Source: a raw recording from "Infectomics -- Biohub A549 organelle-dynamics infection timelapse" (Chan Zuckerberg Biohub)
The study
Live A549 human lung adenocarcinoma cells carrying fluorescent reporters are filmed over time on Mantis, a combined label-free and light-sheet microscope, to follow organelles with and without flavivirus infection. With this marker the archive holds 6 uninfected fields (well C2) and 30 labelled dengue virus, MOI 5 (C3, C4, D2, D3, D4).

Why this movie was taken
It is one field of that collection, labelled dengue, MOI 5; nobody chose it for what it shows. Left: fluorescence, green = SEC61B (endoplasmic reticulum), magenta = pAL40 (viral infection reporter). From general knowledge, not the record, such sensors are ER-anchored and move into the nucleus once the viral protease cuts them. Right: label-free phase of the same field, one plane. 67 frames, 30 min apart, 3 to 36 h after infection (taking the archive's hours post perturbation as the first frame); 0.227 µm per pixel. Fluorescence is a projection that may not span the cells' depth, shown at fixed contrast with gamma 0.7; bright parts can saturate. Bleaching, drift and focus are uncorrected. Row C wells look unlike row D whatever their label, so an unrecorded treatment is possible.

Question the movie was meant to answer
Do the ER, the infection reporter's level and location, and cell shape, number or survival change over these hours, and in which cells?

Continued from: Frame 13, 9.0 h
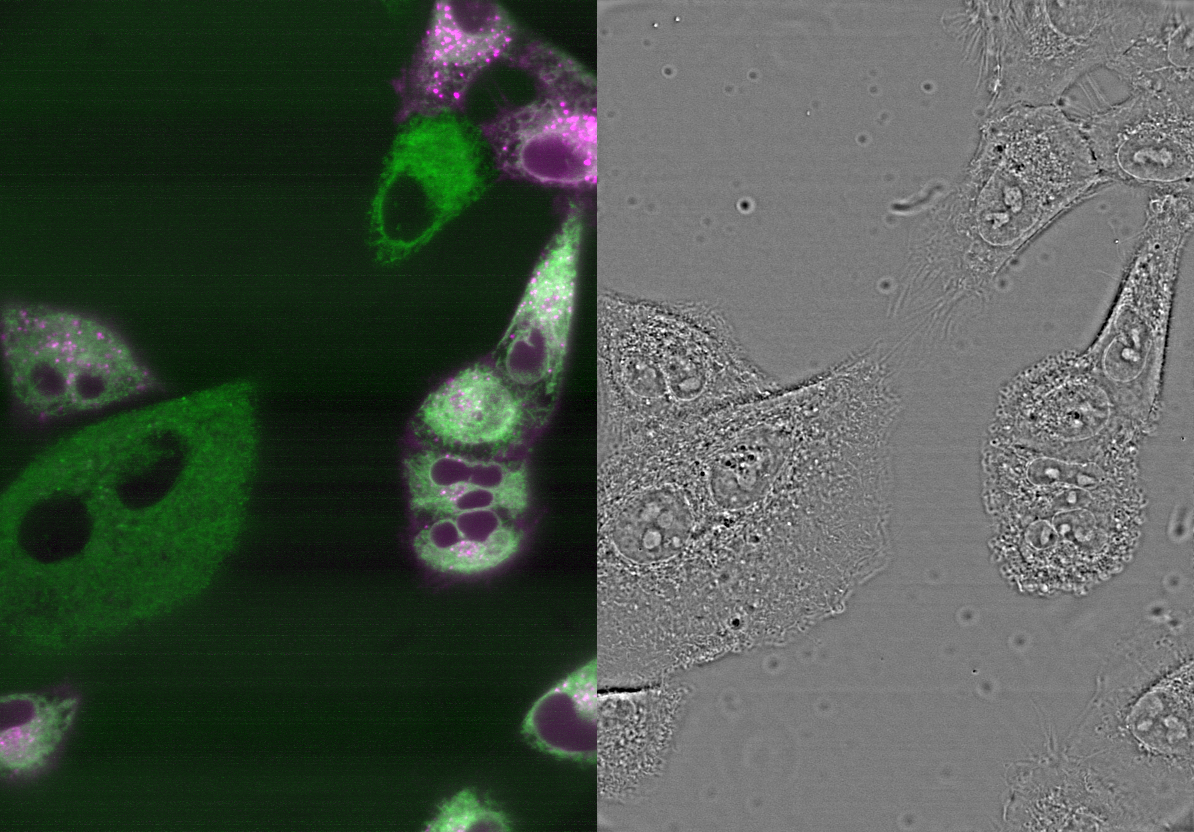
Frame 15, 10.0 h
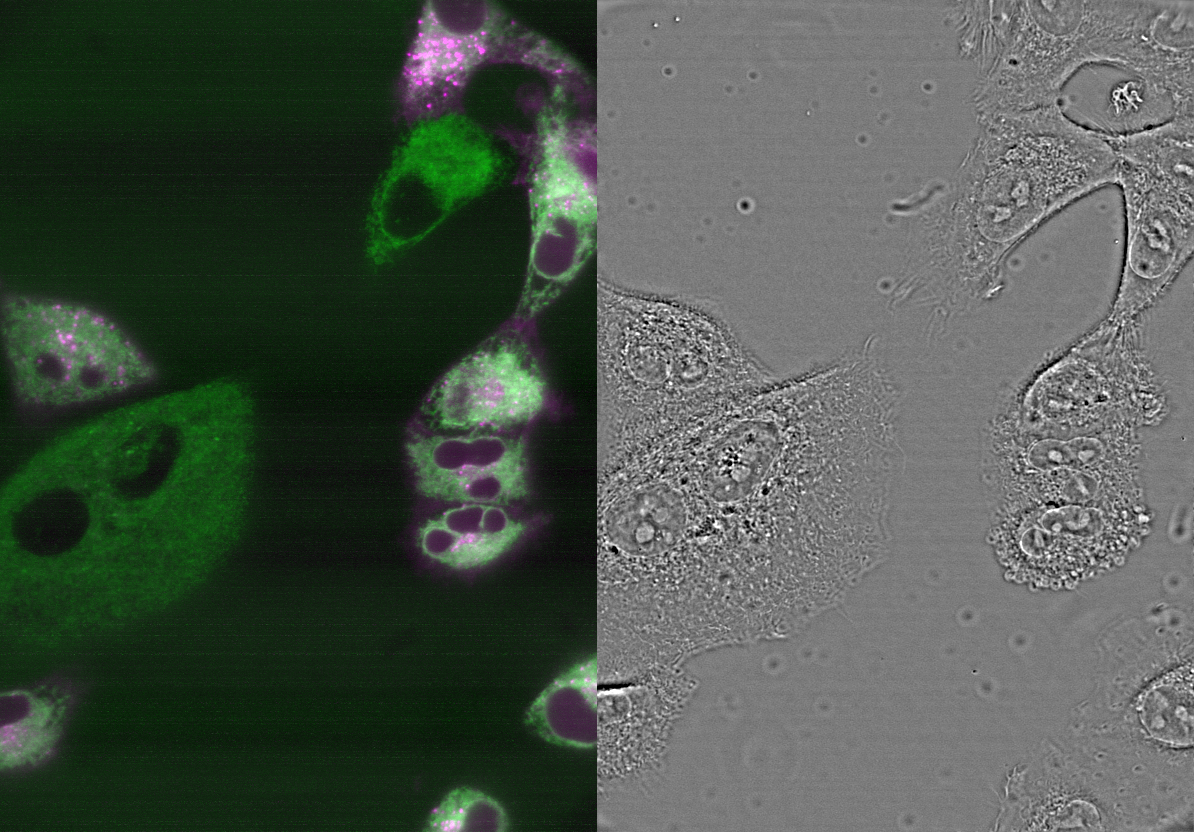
The tight group is splitting up by crawling in opposite directions. Its uppermost cell moves into the upper junction, first meeting the spindle-shaped cell's lower edge, then by 10.0 h pushing ER between it and the lower SEC61B-bright cell. The nucleus follows, keeping its notch, which supports an envelope fold. The rear narrows to a pAL40-positive neck still joined to the next cell, where part of the nucleus shows through the ER again, favouring height or focus over mitosis.

The lowest body, read as one cell at 9.0 h, is now two, each with several nuclei or lobes: an ER-poor gap separates them. They were probably already separate and pressed together, though late cytokinesis is possible.

The gap's strands thin: they are still visible in phase at 9.5 h, but hardly carry pAL40, and only faint traces remain at 10.0 h. Smooth, curved edges surround the gap, suggesting contractile tension. At 10.0 h a convoluted protrusion reaches into it, carrying pAL40 about three times the gap's background and no SEC61B, as the ruffles do; one of the bordering cells is probably ruffling into the space. The pAL40-positive cell above ruffles briefly at 9.5 h. No nucleus gains clear pAL40 signal.

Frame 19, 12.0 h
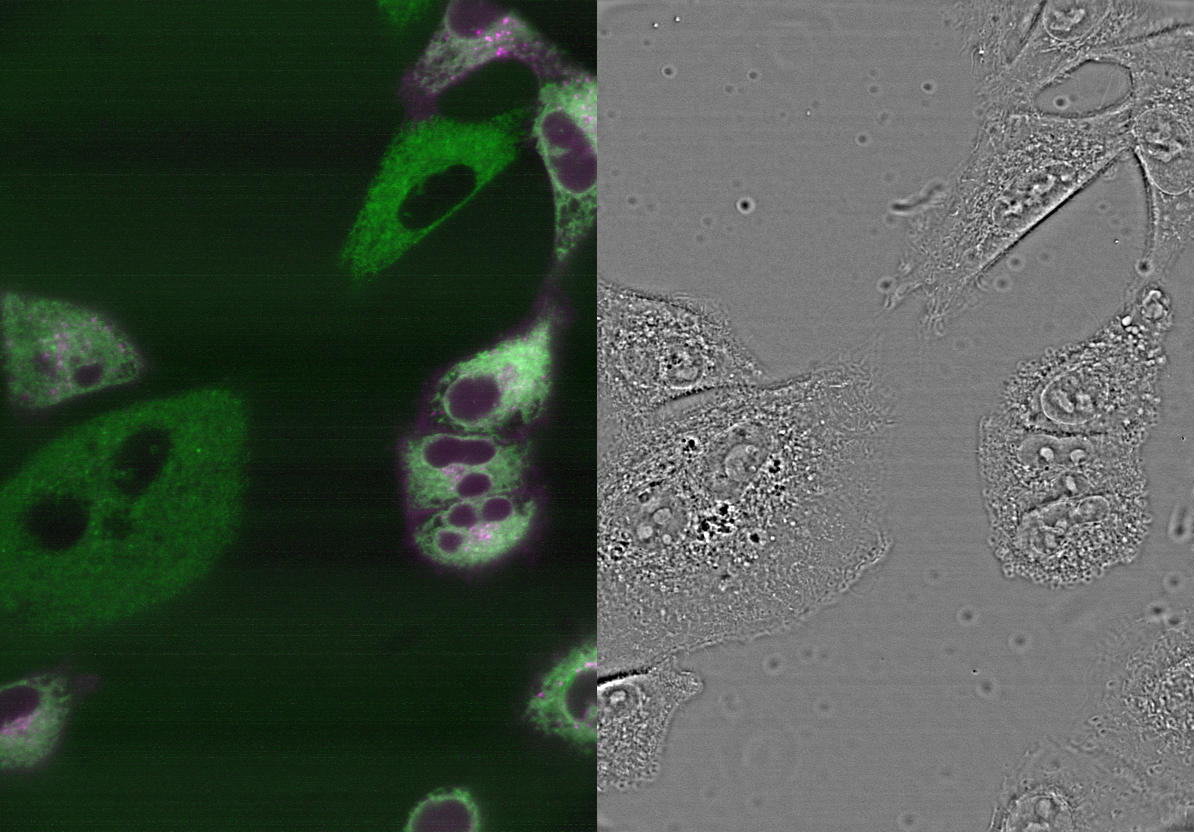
The cell that led the group's advance breaks from its follower, then regains contact. Its neck thins at 10.5 h and parts by 11.0 h, probably as the two cells pull apart. The follower then ruffles on the facing side, and ER fills the arm growing behind that edge, which has met the leader's tail by 12.0 h. The follower's nucleus is clearly dark from 10.5 h, so height or focus, not mitosis, explains its earlier appearance. The leader's envelope notch persists and deepens.

The lower SEC61B-bright cell elongates, and its nucleus stretches with it while its ER spreads along the body, consistent with polarised spreading.

In the large binucleate cell, phase-dark granules accumulate between the nuclei, and SEC61B-poor spots appear there. They are probably fluid-filled vacuoles or endolysosomes, though lipid droplets are possible and nothing ties them to virus.

The ruffle that reached into the gap at 10.0 h is gone by 10.5 h, as short-lived as the other ruffles. Puncta in the topmost pAL40-positive cell diminish, but no nucleus clearly gains signal.

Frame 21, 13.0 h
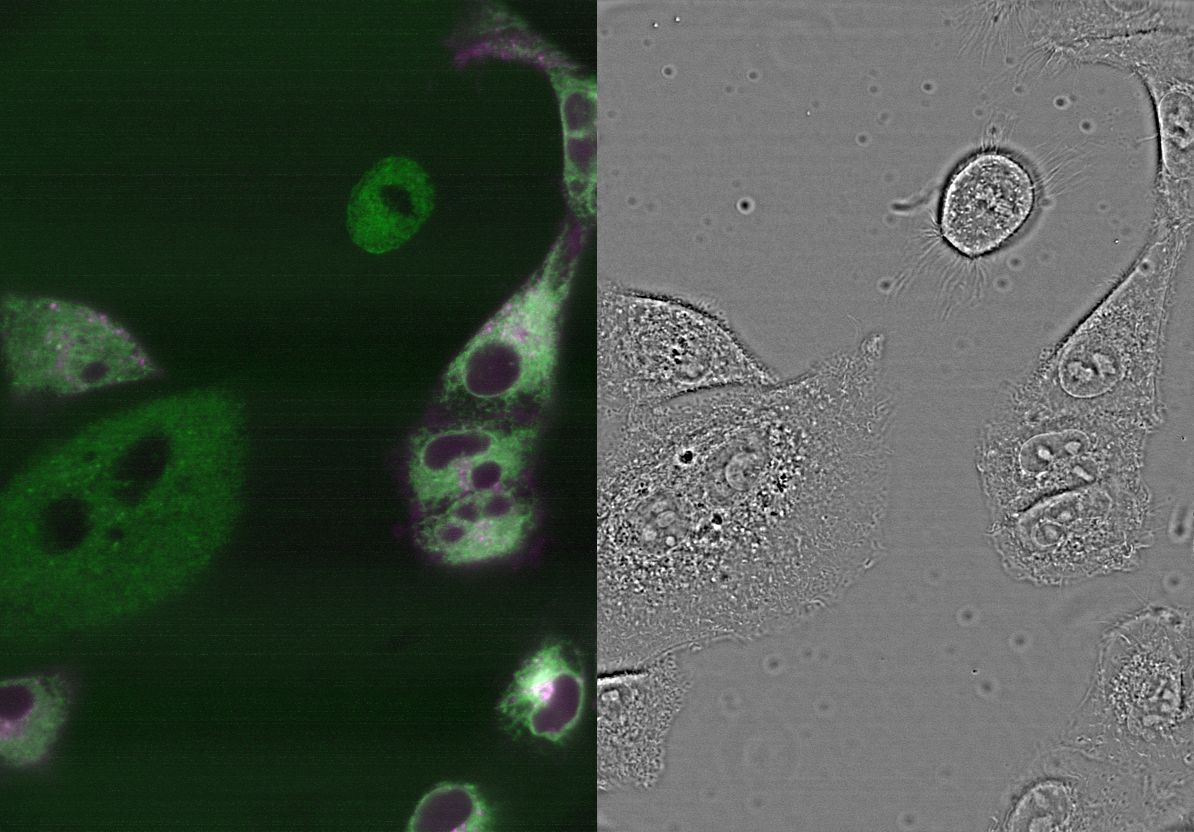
The SEC61B-bright cell beside the upper gap stops spreading and rounds up. It is still stretched and attached at 12.5 h. By 13.0 h it has lost its neighbours, sits as a compact oval amid retraction fibres, and its smooth nuclear void has become a small, irregular ER-free centre. This fits mitotic entry, with ER excluded from the chromosomes, but chromosomes are unlabelled and death or abrupt detachment is not excluded.

The cell at the lower side edge probably divides across the field border. At 12.5 h it is rounded on thick retraction fibres, its nuclear envelope has gone, ER lies in curved sheets, pAL40 puncta are dispersed, and its outline is pinched at the border as a furrow would be. By 13.0 h it has respread around a kidney-shaped, SEC61B-lined nucleus, with ER and pAL40 packed beside it, as in an early daughter; any sister would lie outside the field. pAL40 stays lower in this new nucleus than in the cytoplasm.

The topmost cell also withdraws, while the follower elongates toward the leader, whose nucleus now looks nearly split by its envelope fold. The binucleate cell's granules disperse, so their accumulation was reversible. No nucleus shows convincing pAL40 release.

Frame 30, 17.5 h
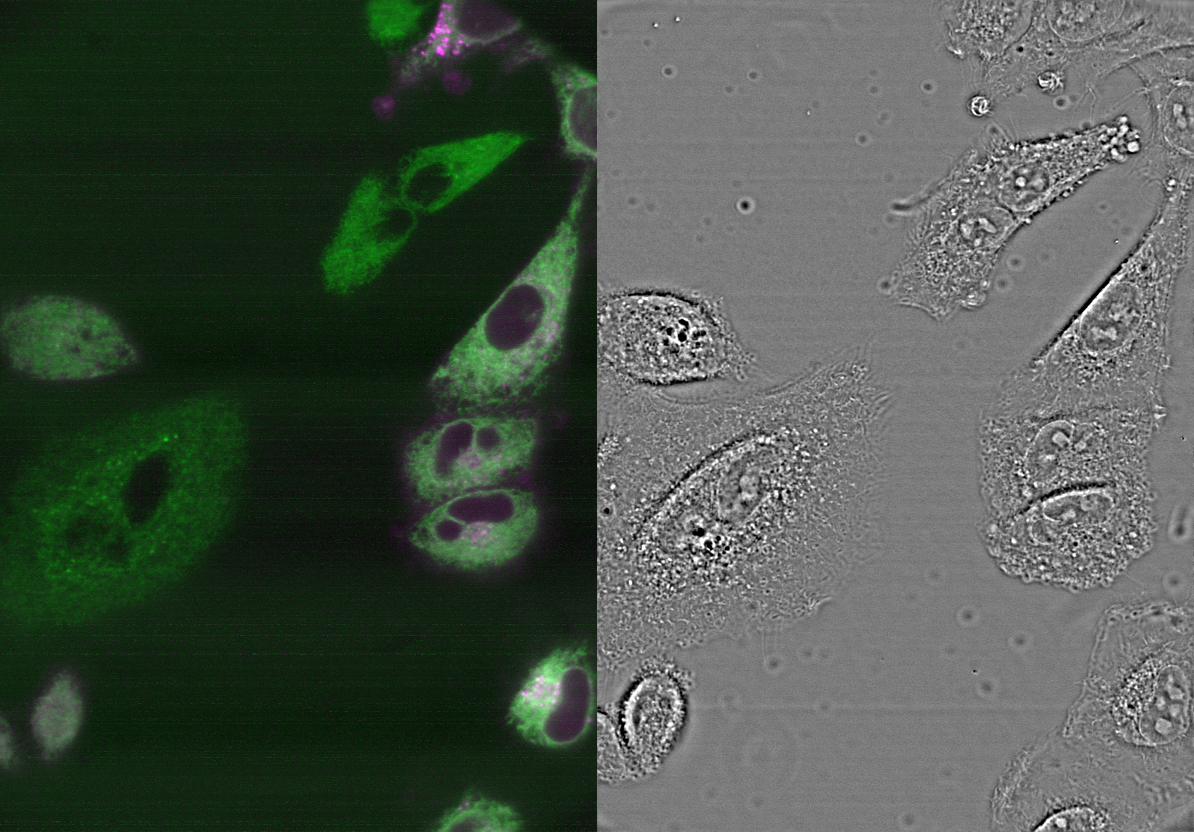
The cell that rounded up at 13.0 h was in mitosis. By 13.5 h it has become two daughters, each with a SEC61B-lined nuclear envelope and cytoplasm spreading away from its sister, which rules out death or detachment. The young envelopes are lobed, and SEC61B-lined folds still cross the nuclei at 17.5 h. The daughters move together until their envelopes nearly touch.

Two other cells probably divide at the field edges. Beneath the large binucleate cell, one rounds at 14.5 h with ER in peripheral sheets; at 15.5 h two bodies part, one blebbing heavily with broken-up ER, and neither visible part has respread by 17.5 h. The group's former leader loses its nuclear void and pulls back on retraction fibres at 15.5 h, blebs at 16.0 h and shows a smooth nucleus without the old notch at 16.5 h; any sister is out of view.

The pAL40-positive, smaller binucleate cell contracts and its ER covers the nuclei, probably as it thickens. The topmost cell's pAL40 puncta brighten, and it throws out SEC61B-poor, pAL40-positive ruffles. SEC61B spots increase in the large binucleate cell, but with pAL40 no longer above background there they cannot be tied to virus. Nuclei of the clearly resolved pAL40-positive cells stay darker than cytoplasm, so cleavage remains undetected.

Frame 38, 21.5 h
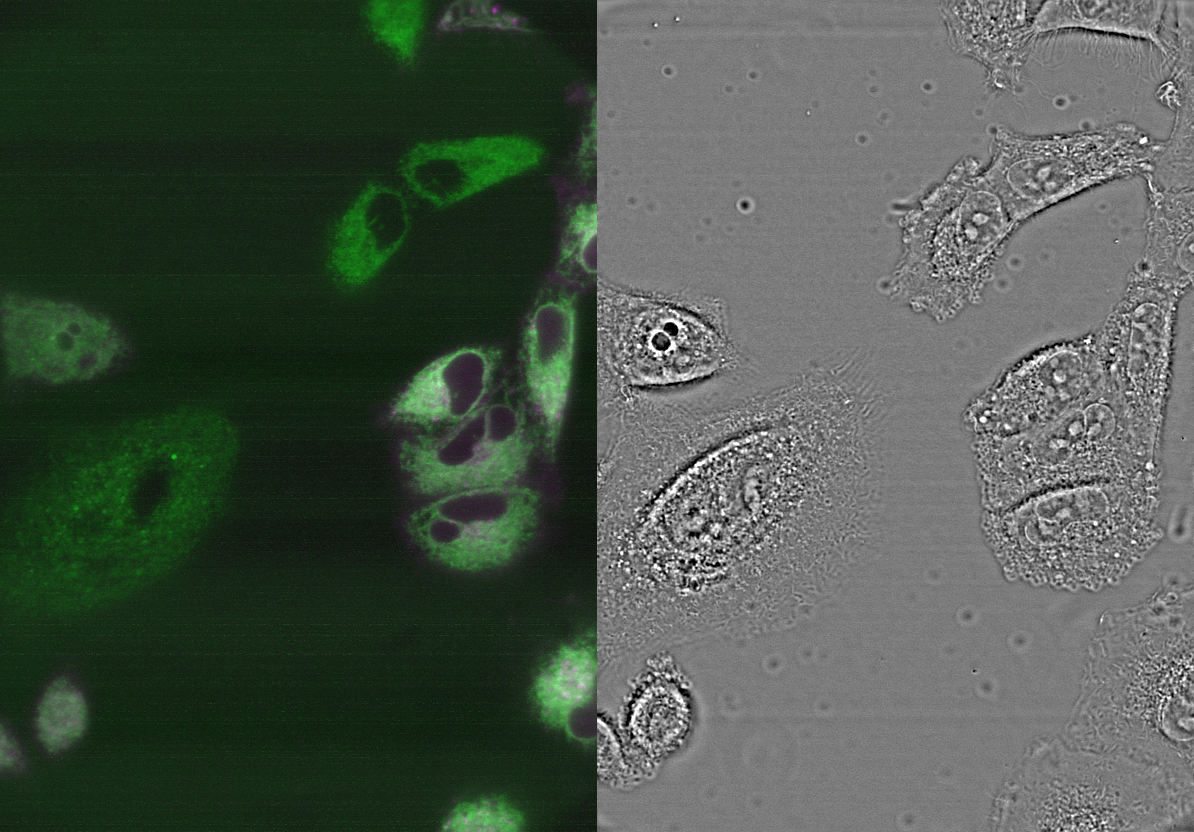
The tapered, pAL40-positive cell above the two multilobed cells completes mitosis quickly, so sensor-bearing cells are still cycling. Its nucleus is intact at 19.0 h. At 19.5 h the cell is an oval with a plate-like band in phase and ER around an irregular centre, matching metaphase, and by 20.0 h two daughters have SEC61B-lined envelopes. They spread apart as their nuclei enlarge, one elongating beside the group. Envelope breakdown should let soluble sensor mix with the chromosomes, yet both new nuclei stay darker than cytoplasm, so there is still no sign of cleavage.

The earlier SEC61B-bright daughters stay paired, and SEC61B strands still enter their nuclei, so their envelope folds outlast mitotic exit by hours.

In the smaller binucleate, pAL40-positive cell, phase-dark bodies swell into large round vacuoles matching SEC61B-free holes, break into small ones around 20 h and swell again by 21.5 h, probably through fusion and fission of endolysosomes; a viral cause is unproven. The topmost cell retracts, leaving fibres. The two lower-edge bodies remain compact six hours after parting, longer than usual for daughters to respread.

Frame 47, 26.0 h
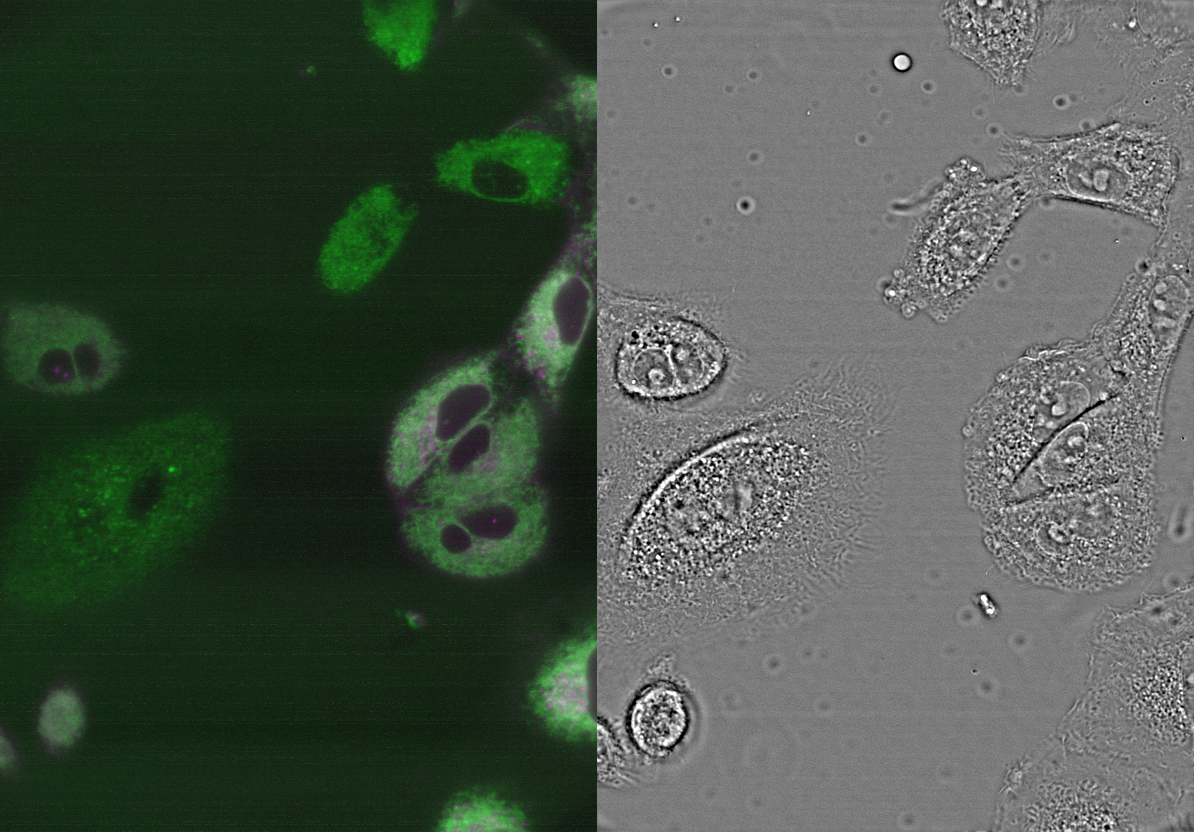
New pAL40 foci appear within the nuclear outlines of two cells, but the surrounding nucleoplasm stays darker than the cytoplasm. In the lowest cell of the group a focus persists from 24.0 to 26.0 h; in the smaller binucleate, vacuolated cell, one focus is present from 23.5 h and a second by 25.0 h. Released sensor would be expected to fill the nucleus, so these are more likely nuclear aggregates, material in envelope folds, or cytoplasmic puncta above or below it in projection. Cleavage remains unproven.

The vacuolated cell's large vacuoles give way to smaller ones from 22.0 h, so the swelling was reversible. By 23.5 h its two nuclei, hidden since it thickened, are visible again side by side.

The upper two cells of the group press together along a sharp boundary, and their nuclei align with it. The SEC61B-bright daughters draw apart. The lower one narrows, blebs at its edges and loses its clear nuclear void by 26.0 h, but phase still shows nucleoli, so ER covering the nucleus as the cell thickens is likelier than mitotic entry; early stress remains possible. The lower-edge cell tightens into a phase-bright sphere, its fate unresolved.

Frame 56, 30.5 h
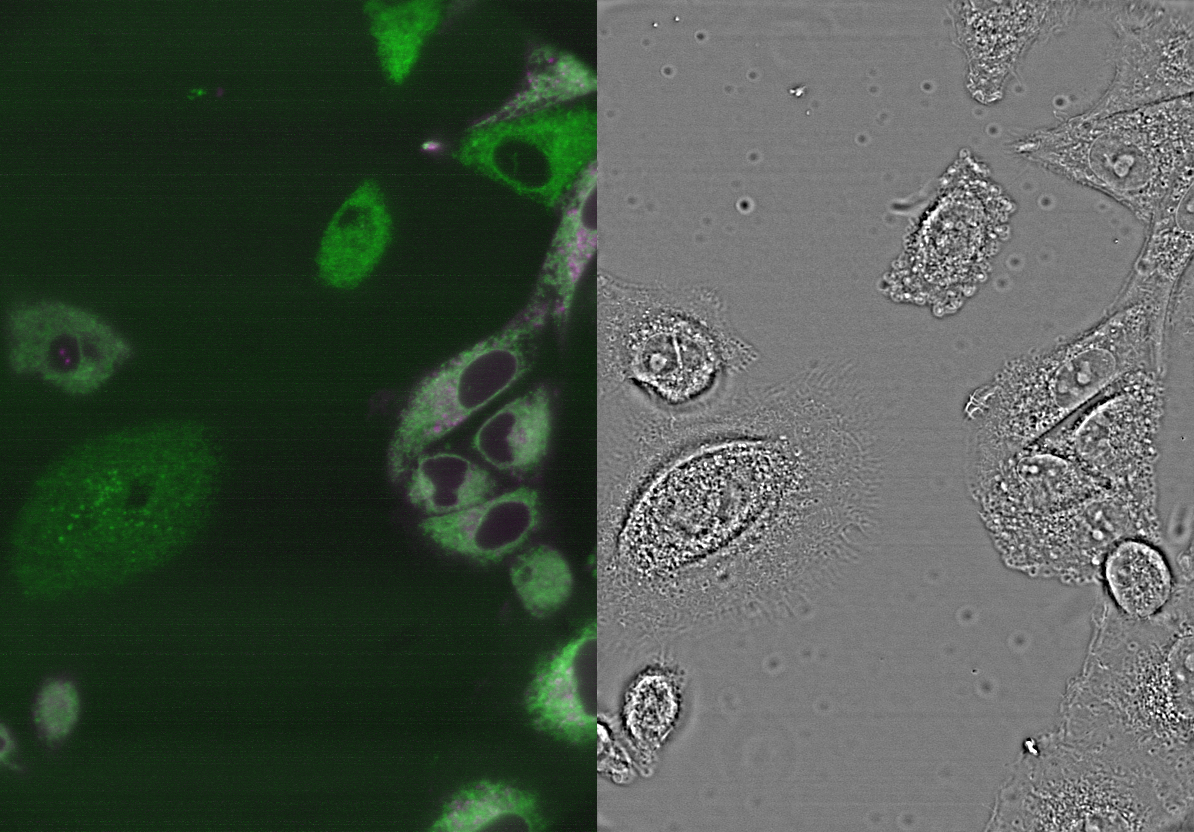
Two neighbours in the tight group divide about an hour apart, so sensor-bearing cells are still cycling this late. The lowest, which had two nuclei or lobes, rounds at 27.5 h, its SEC61B-marked ER stacked in curved sheets around an irregular ER-free centre. By 28.5 h one product is respreading around a single nucleus. The other remains a phase-bright ball; it shows at most a small ER-free void, off-centre from 29.5 to 30.5 h, perhaps because its nucleus lies mostly outside the imaged depth, or from missegregation.

The middle cell, still with a small extra nucleus at 27.0 h, rounds at 28.0 h and becomes two daughters by 29.5 h. Their nuclei are lobed, as in the earlier young daughters. All three resolved new nuclei stay darker than cytoplasm in pAL40, so there is still no sign of cleavage.

The narrowed SEC61B-bright daughter regains its nuclear void at 26.5 h and loses it again at 28.0 h; such flickering fits ER shifting over the nucleus, not mitosis. It loses its tether to its sister by 30.0 h but keeps blebbing, so stress remains possible. The vacuolated cell's pAL40 foci persist without filling its nucleus.

